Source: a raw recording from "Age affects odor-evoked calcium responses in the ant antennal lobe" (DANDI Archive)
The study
The authors image the antennal lobe of living clonal raider ants (Ooceraea biroi) during odour stimulation and ask whether odour coding differs between young, nurse-like workers (about two weeks old) and older, forager-like workers (about two months old). Five general odorants, two alarm pheromones (3% or 48% in paraffin oil) and the solvent were given.

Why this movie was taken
It is one trial of that collection, not chosen for what it shows: a 61-day-old worker given 3% 3-hexanone, a general odorant, triggered from 2.4 to 7.4 s. GCaMP6s in Orco-positive olfactory sensory neurons reports calcium in their axons in the glomeruli (two-photon). Right antennal lobe; up is lateral, right is anterior. Top row: mean of 4 planes 25-70 µm deep; bottom row: mean of 4 planes 85-130 µm deep; glomeruli outside these planes are missed. Left: fluorescence, contrast set per row. Right: dF/F against the first 3 volumes (dark grey none, brighter a rise, black a fall). 40 volumes, 1.21 s apart, 0 to 47.18 s; 0.385 µm per pixel. Planes were aligned in x and y only; depth motion can give flicker or lobe-wide mottling, and bleaching slow dimming.

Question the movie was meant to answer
Does calcium in the sensory axons change around the odour, and if so where, when and for how long?

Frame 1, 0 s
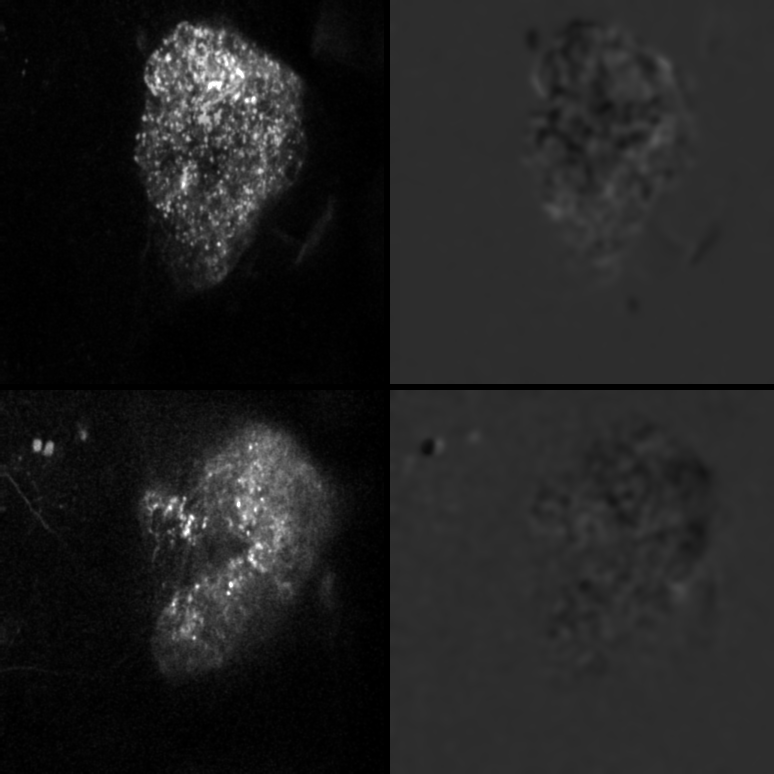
The antennal lobe of this 61-day-old ant is at rest before the odour, with its glomeruli filled by axon terminals of Orco-positive olfactory sensory neurons. Their cell bodies sit in the antenna, where an odorant binding a receptor-Orco complex opens a cation channel. Spikes then travel down the axons, and calcium enters the terminals and drives transmitter release onto projection neurons and local interneurons. In ants, neurons sharing a receptor generally converge on one glomerulus, so an odour is represented by which of the roughly 500 glomeruli light up. The trial asks which of these terminals 3-hexanone recruits, and for how long.

GCaMP6s already outlines the lobe: resting fluorescence is dense and punctate in the shallow planes, probably from axon bundles and varicosities. In the deeper planes, labelled neuropil curves around a dim core, which probably holds processes of unlabelled neurons. This brightness mixes sensor expression with resting calcium, so bright spots need not be active ones.

No glomerulus-sized calcium rise is evident. The fine mix of small rises and falls, with paired light and dark edges, fits slight tissue motion, and this volume is itself part of the baseline.

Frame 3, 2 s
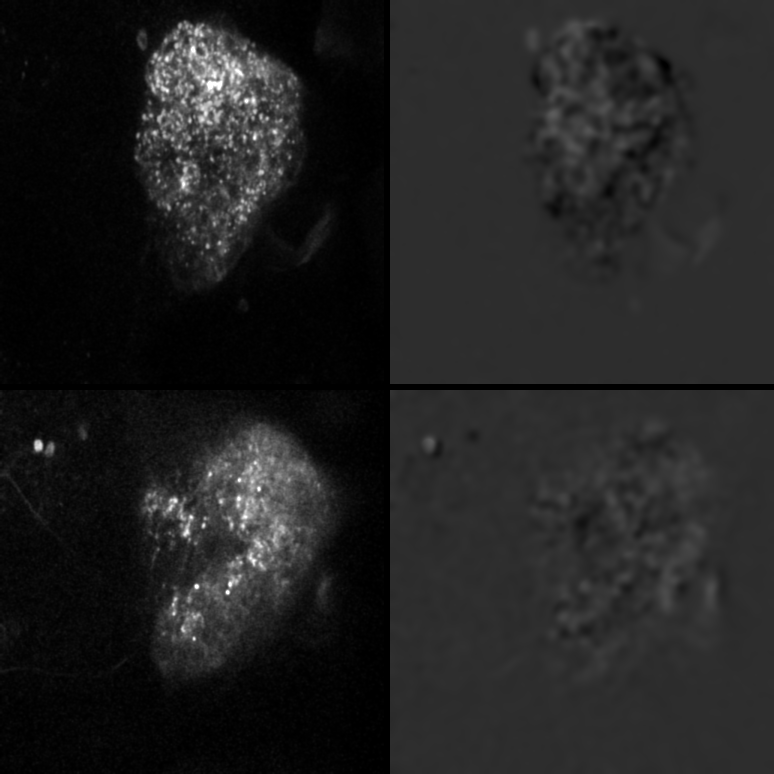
The sensory axons still show no clear odour response. This volume begins at about 2.4 s, just as the valve is triggered, and odour must still reach the antenna, open receptor-Orco channels and drive spikes to the lobe. GCaMP6s then needs a further fraction of a second to brighten, so little evoked calcium is expected yet.

The shallow neuropil has largely swapped its faint rises and falls since the first volume, with lateral and central patches now up and the edges down. Calcium entry probably does not explain this, because a curved strand and small bodies outside the lobe also come into view or brighten. The brain has more likely shifted slightly in depth, perhaps through muscle or haemolymph movement. The mirrored pattern is also partly built in, since all three volumes so far define the baseline and their deviations must roughly cancel. A real response should therefore exceed this mottling and hold its place across volumes.

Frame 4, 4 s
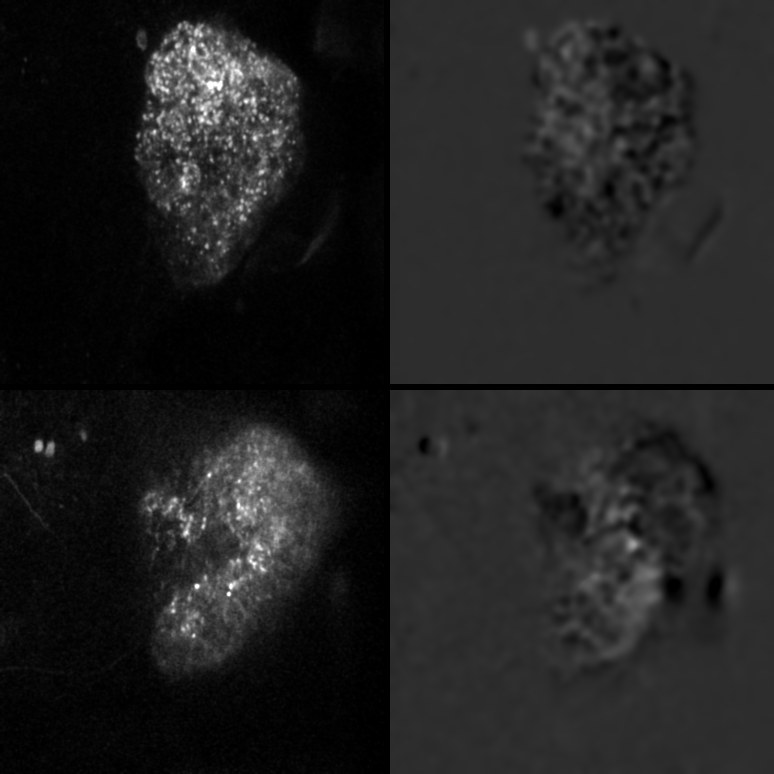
The deeper sensory axons may be starting to respond, but the brain has also moved, so this volume alone cannot show it. It falls within the odour pulse, about one volume after the trigger, late enough for receptor currents and spikes to have reached the terminals. GCaMP6s is brighter across the medial part of the deep neuropil, most along its anterior side, with a small bright spot near the dim core.

Motion explains at least part of this. The lateral-anterior rim darkens, small bodies outside the lobe leave paired dark and light edges, and structures beside the anterior border fade in both depth ranges. Rounded outlines, probably glomeruli, also stand out better medially, as if slightly different tissue had come into focus. The rise is broad and streaky rather than confined to one glomerulus.

The shallow terminals keep much the same mottling, with no distinct response. Calcium entry would gain support if the medial rise persists as the surrounding structures settle.

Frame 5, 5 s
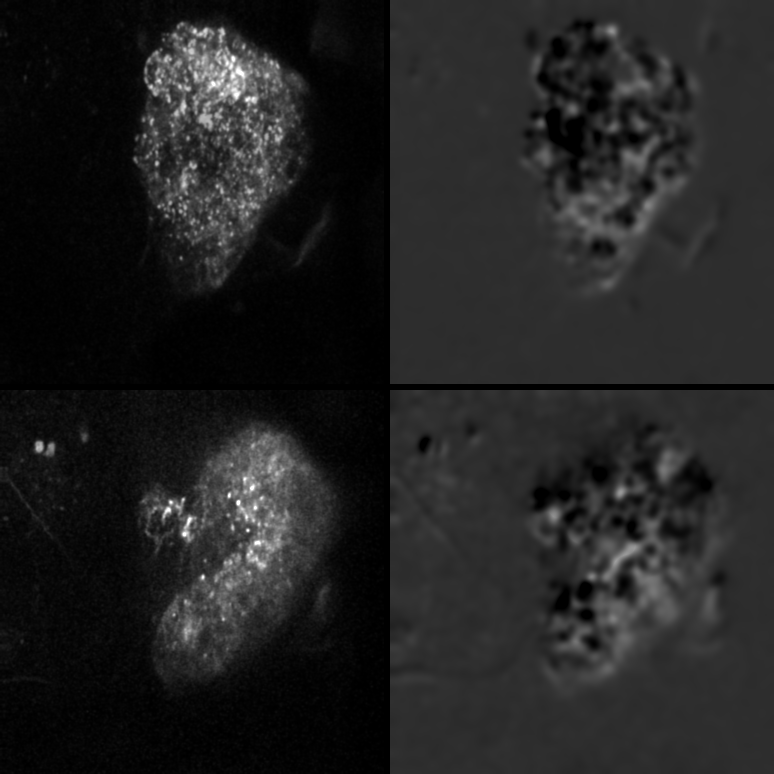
The brain moves strongly during the odour pulse, and this hides most of whatever calcium the sensory axons may be taking up. In the shallow planes, GCaMP6s falls deeply over the posterior-central neuropil but rises medially and along the anterior-medial border. The resting image changes to match: a dim centre appears, the outline shifts, and fine strands come into view outside the lobe at both depths. Different tissue has therefore probably entered the planes. Odour-driven inhibition would not explain such abrupt, patchy falls alongside new structures.

One deep patch may already be a response. In the lateral-anterior neuropil, GCaMP6s rises by roughly 40% in a compact area that was at baseline one volume before, about 2.4 s after the trigger. That timing suits the first evoked calcium in one glomerulus, but the raw fluorescence shows no distinct structure there yet and the shift could contribute.

The deep medial rise seen one volume earlier is now broken posteriorly by dark spots, while a diffuse patch remains toward the anterior side, beside a streak along the core. Both could hold evoked calcium, but nearby structures outside the lobe brighten too.

The largest displacement comes between about 4 and 5 s, with the valve open, so the ant may be moving in reaction to the odour. Smaller shifts began before the odour could act, so spontaneous muscle activity is equally possible.

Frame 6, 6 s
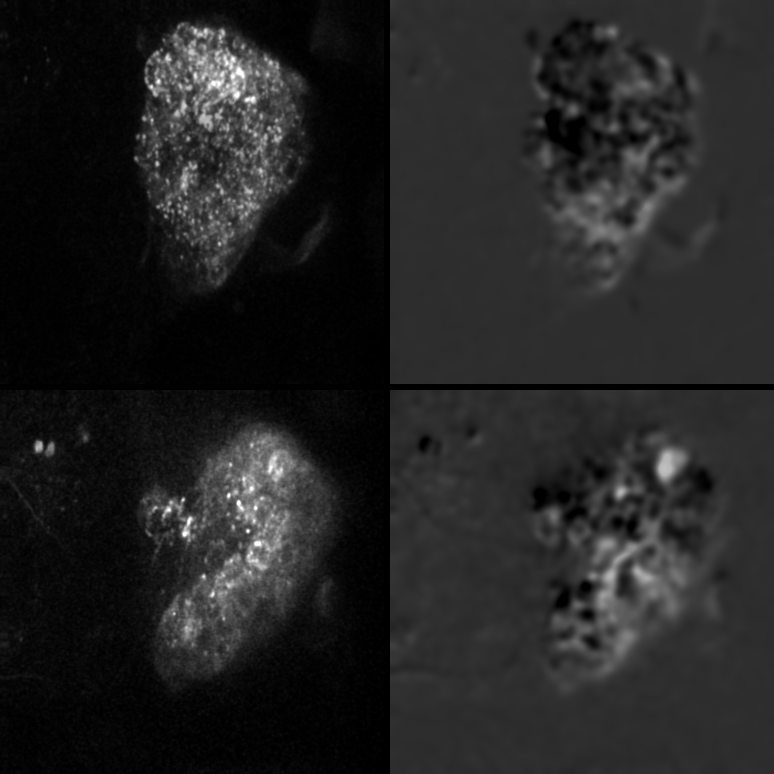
One glomerulus in the lateral-anterior part of the deep neuropil now responds, the first convincing calcium rise in these sensory axons. GCaMP6s there climbs from about 40% to about 100% above baseline in one volume, as a sharply bounded patch roughly 9 µm wide, and the terminals stand out in the raw fluorescence as a small bright ring. The surrounding mottling and the bodies outside the lobe have barely changed, so motion is a poor explanation. Axons sharing a receptor sensitive to 3-hexanone are probably firing together, with calcium entering their terminals faster than it is cleared.

The rise comes while the odour valve is still open, about 3.6 s after the trigger, and the fainter patch seen here one volume earlier was probably its onset.

The deep neuropil beside the core also brightens, and the streak there about doubles although the brain holds nearly the same displaced position. Displacement put the streak in view, but this further growth is more like weak recruitment of other terminals. The shallow terminals keep their displaced pattern, with no comparable focal response.

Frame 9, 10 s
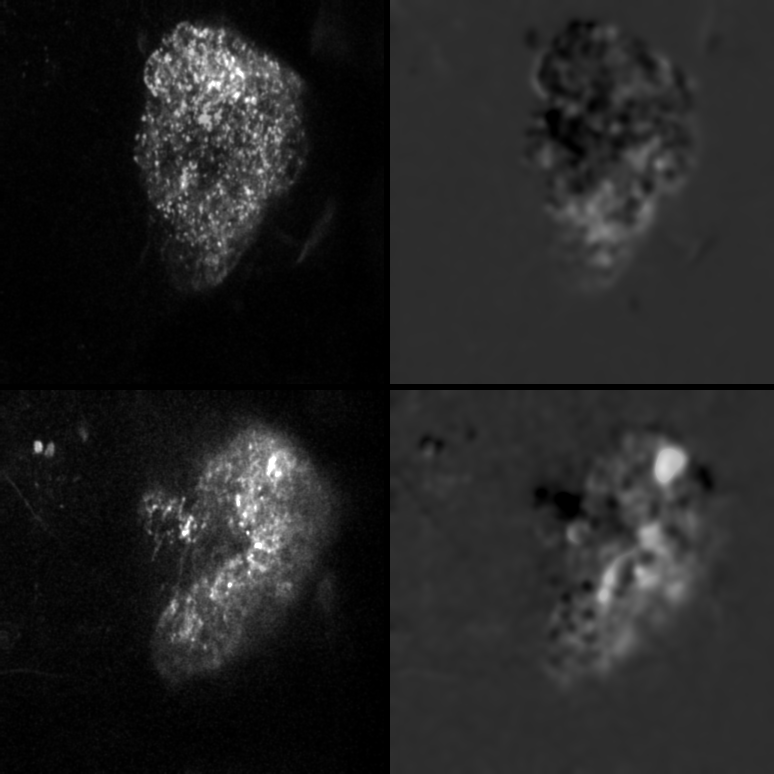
Calcium in the responding glomerulus keeps rising after the odour valve closes at 7.4 s. GCaMP6s there climbs from about 100% above baseline at 6 s to about 145% at 8 s and 165% now, over 2 s after closure, and the ring in the raw fluorescence has brightened most on its posterior side until it saturates the display. The same terminals stay lit at a fixed place, supporting sustained firing by one receptor class. Odour lingering in the airstream or antenna and slow receptor-Orco shut-off could each keep calcium entering; GCaMP6s decay alone would not let the signal go on rising.

The brain meanwhile settles partly back, as dark spots in the posterior-medial deep neuropil fade and the shallow anterior-medial edge rise weakens. Against this quieter background, broader patches on the anterior side of the core persist and look more compact, and the one at the core's anterior edge has itself grown since 6 s, so weaker recruitment of other glomeruli is now more plausible. The streak along the core grew until about 8 s while the brain held its displaced position, then dimmed as it settled, so it probably mixes displacement with real signal. The shallow terminals still show no comparably strong focal response.

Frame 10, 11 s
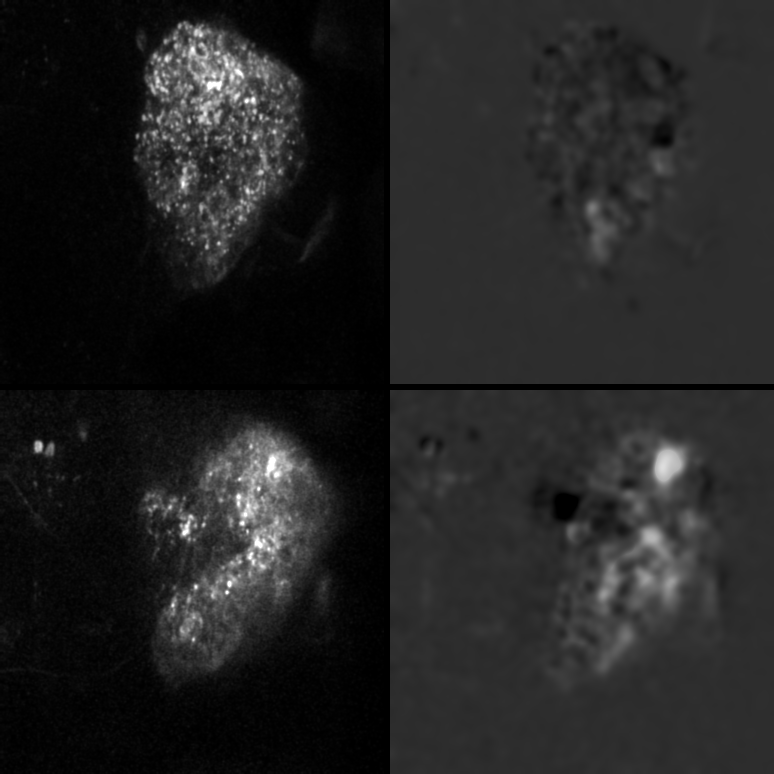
The responding glomerulus stays active about 3.5 s after the odour valve closes, while the brain returns close to its resting position. In the shallow planes, most of the posterior-central fall and medial rise disappears within one volume, confirming that displacement caused most of that pattern. GCaMP6s in the lateral-anterior deep glomerulus hardly changes over the same step, so its calcium signal does not depend on the shift.

The deep patches on the anterior side of the core also survive, making weaker recruitment of other terminals more likely. The streak along the core has broken up, so it probably owed more to displacement.

Two compact falls now stand out: one at the posterior edge of the deep lobe, where dark spots were already present, and one near the shallow anterior edge. Reduced firing or presynaptic inhibition could lower calcium there, but the shallow fall has a rise just medial to it, as residual displacement would give. A shallow medial patch also remains, and needs to persist before it counts as a response.

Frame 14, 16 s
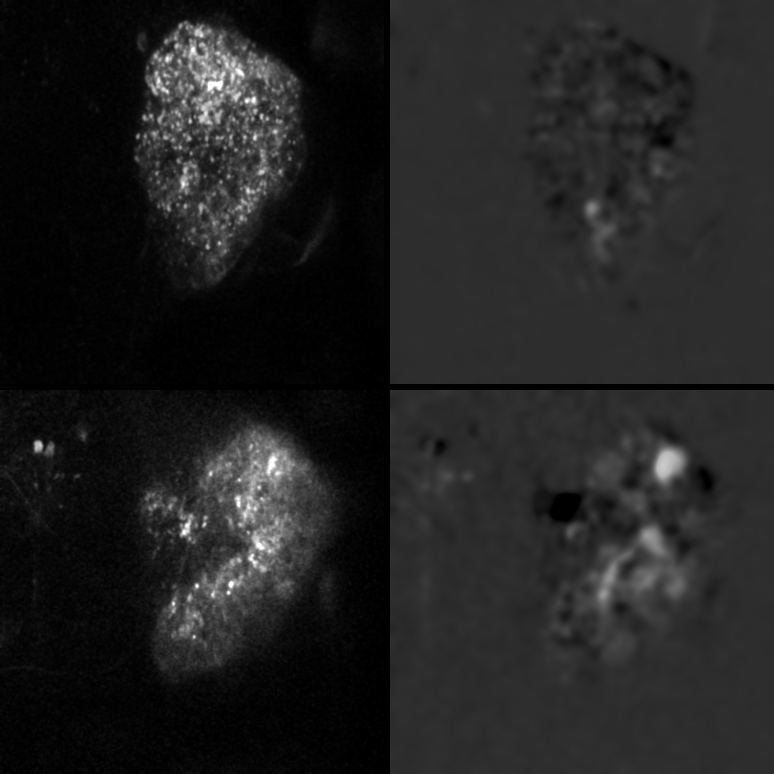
The receptor class feeding the lateral-anterior deep glomerulus probably keeps firing, but more weakly, more than 8 s after the odour valve closed. GCaMP6s there held its peak until about 12 s and has since fallen by about a quarter, from roughly 165% to 125% above baseline. That still far outlasts GCaMP6s decay, so lingering odour or slow recovery of the receptor neurons is more likely. Small depth offsets could add to or subtract from the level, but the patch stays compact while motion-related mottling around it comes and goes.

The deep patches anterior to the core also persist, including a compact one at its anterior edge, consistent with weaker recruitment of other terminals. The more medial deep rise has thinned. The streak along the core, which I described as broken up, is continuous again, so its shape follows small shifts but some signal underneath may be real.

The deep posterior fall holds steady with a small rise just medial to it. A lasting displacement would give that pairing, though its steadiness means inhibition cannot be excluded. The shallow medial patch also stays near the level it had at 11 s while the mottling around it varies, so a weak response there is becoming more plausible.

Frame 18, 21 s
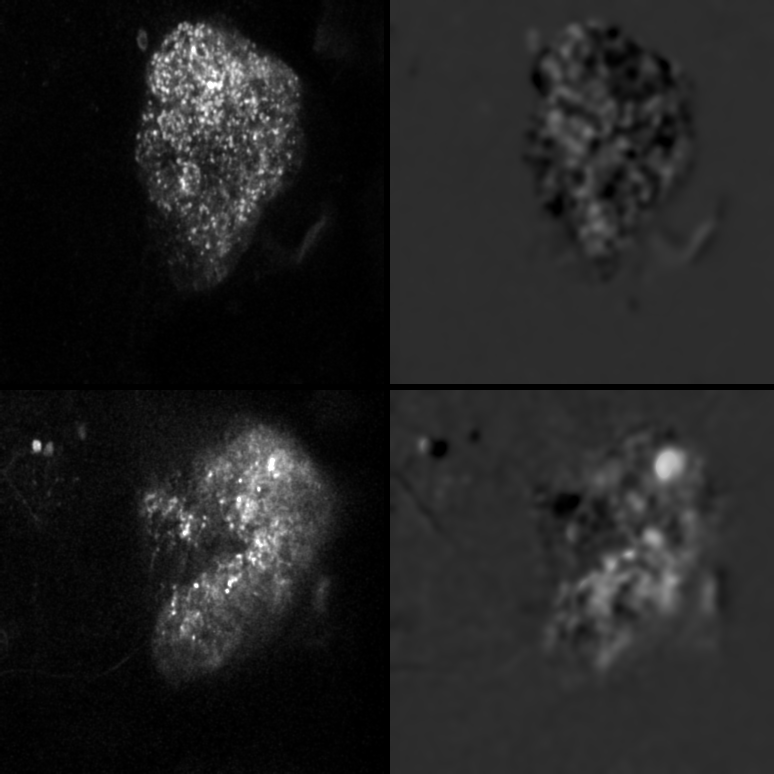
The sensory axons in the lateral-anterior deep glomerulus remain strongly active about 13 s after the odour valve closed, even as the brain shifts again. GCaMP6s there dipped at about 17 s and has climbed back to roughly 140% above baseline, a little above its level at 16 s and still below the peak. A dip and return this small may be firing or focus, but calcium entry must still roughly match clearance. Odour lingering on the antenna or slow receptor-neuron recovery could sustain firing; this trial cannot separate them.

The new shift comes mainly in the last two volumes: the shallow lobe, quiet until about 18 s, breaks into fine mottling, and structures outside the anterior border reappear at both depths. The shallow medial patch loses its outline in that pattern, although GCaMP6s there has declined only gradually since 16 s, so a weak response is obscured rather than disproved. The broad, granular deep medial rise is probably displacement, since it spreads with the shift.

The compact patch at the anterior edge of the core persists at about its 16 s strength, consistent with continued weak recruitment. The deep posterior fall shrinks during the shift, favouring displacement over inhibition.

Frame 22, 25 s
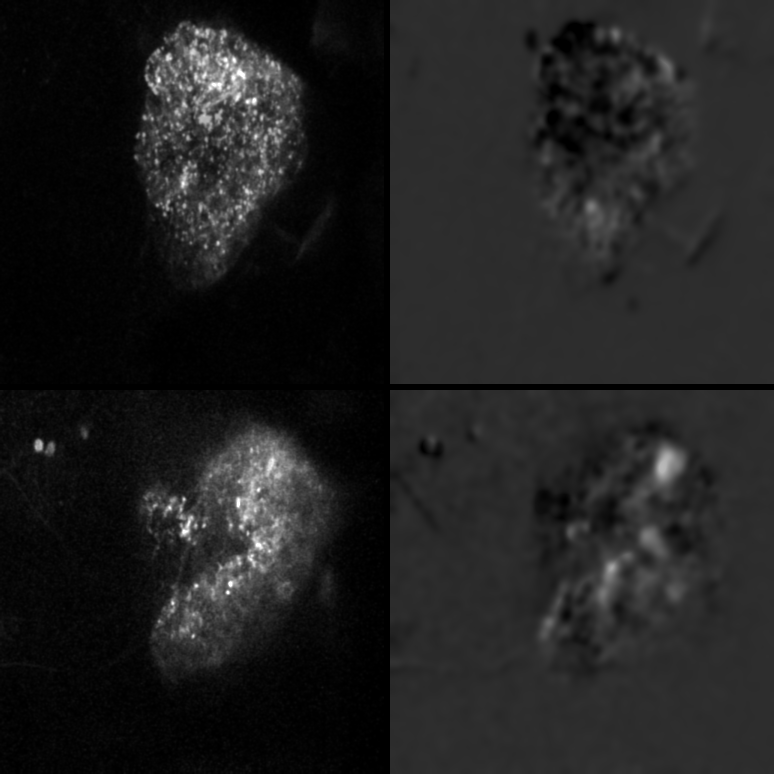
The receptor class feeding the lateral-anterior deep glomerulus is probably starting to recover, about 18 s after the odour valve closed. GCaMP6s there slips from about 140% above baseline at 21-22 s to about 120% at 24 s, then drops to about 90% and loses its sharp outline at 25 s. The slow part precedes any large movement and fits waning firing. The last step coincides with another brain shift, so there reduced calcium entry cannot yet be separated from the terminals moving partly out of the planes.

The shallow lobe shows the shift best: its mottling holds until 24 s, then gives way within one volume to a broad posterior-lateral fall and a medial rise. A small body beside the posterior-lateral edge vanishes and a dim centre reappears, much as at 5 s, so inhibition is unlikely.

The broad deep medial rise thins out, supporting displacement as its main cause. Left standing are the compact patch at the anterior edge of the core and a rounded one anterior-medially, where a faint ring is visible, probably weakly recruited glomeruli. The core-edge patch has also weakened, from about 60% at 21 s to about 40%, in step with the main glomerulus.

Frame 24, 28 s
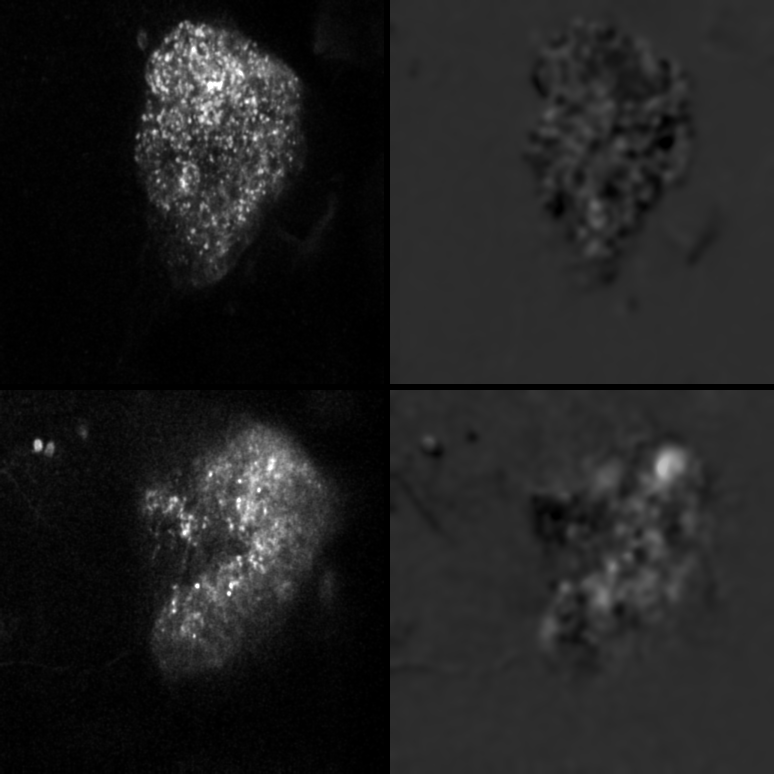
The receptor class feeding the lateral-anterior deep glomerulus is still active about 21 s after the odour valve closed, but at a lower level. GCaMP6s there is compact and sharply edged again as the brain moves partly back, yet it regains little, from about 90% above baseline at 25 s to just under 100% now, against 140% at 21 s. Terminals slipping out of the planes therefore explain only part of the weakening at 25 s; the rest is probably a real fall in calcium as firing wanes, although an incomplete return in depth could also lower it. A rise still this large favours continued firing, from lingering odour or slow receptor-neuron shut-off.

The shallow lobe shows the movement: its broad posterior-lateral fall vanishes by 27 s, and the small body beside that edge reappears, confirming displacement rather than inhibition. Fine mottling then replaces it at 28 s, breaking up the outline of the shallow medial patch.

The weaker deep candidates fade as well. The core-edge and anterior-medial patches are recognisable at 27 s but merge into granular mottling at 28 s, and the core-edge rise is now well under half its peak. The deep posterior fall also lightens and returns, as shifting tissue would. A faint rounded rise posterior to the main glomerulus needs to persist before it counts.

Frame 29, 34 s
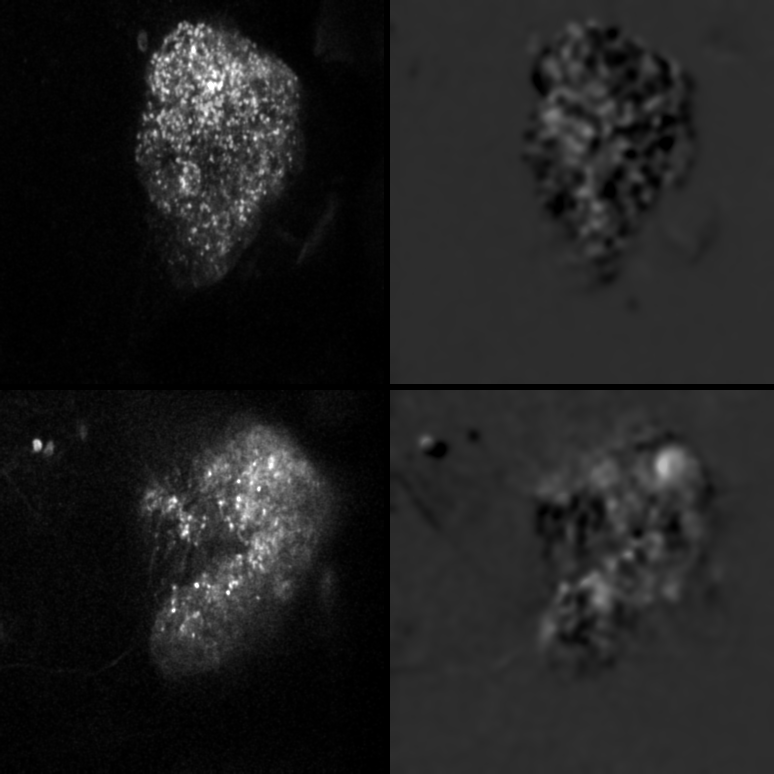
The receptor class feeding the lateral-anterior deep glomerulus remains active more than 26 s after the odour valve closed, at a reduced and slowly ebbing level. GCaMP6s there stays compact and between about 90 and 98% above baseline from 27 to 34 s, little more than half its peak near 12 s. A slow decline in firing would fit lingering odour clearing or receptor neurons recovering; over this interval alone the drop is small and the brain is still moving.

The shallow axons give a brief test: at 29 s most of their mottling vanishes for one volume, then returns at 30 s, far too abruptly and widely for calcium dynamics. The medial patch stands out again in that quieter volume, though weaker than at 16 s. Weak recruitment that is now fading is possible, but a strand outside the lobe brightens too, so displacement also remains.

In the deep planes, the rounded anterior-medial patch is distinct again by 33 s and matches a small bright structure in the raw fluorescence, keeping it a candidate glomerulus. The core-edge patch has largely sunk into the mottling. The faint rise posterior to the main glomerulus is too inconsistent to count.

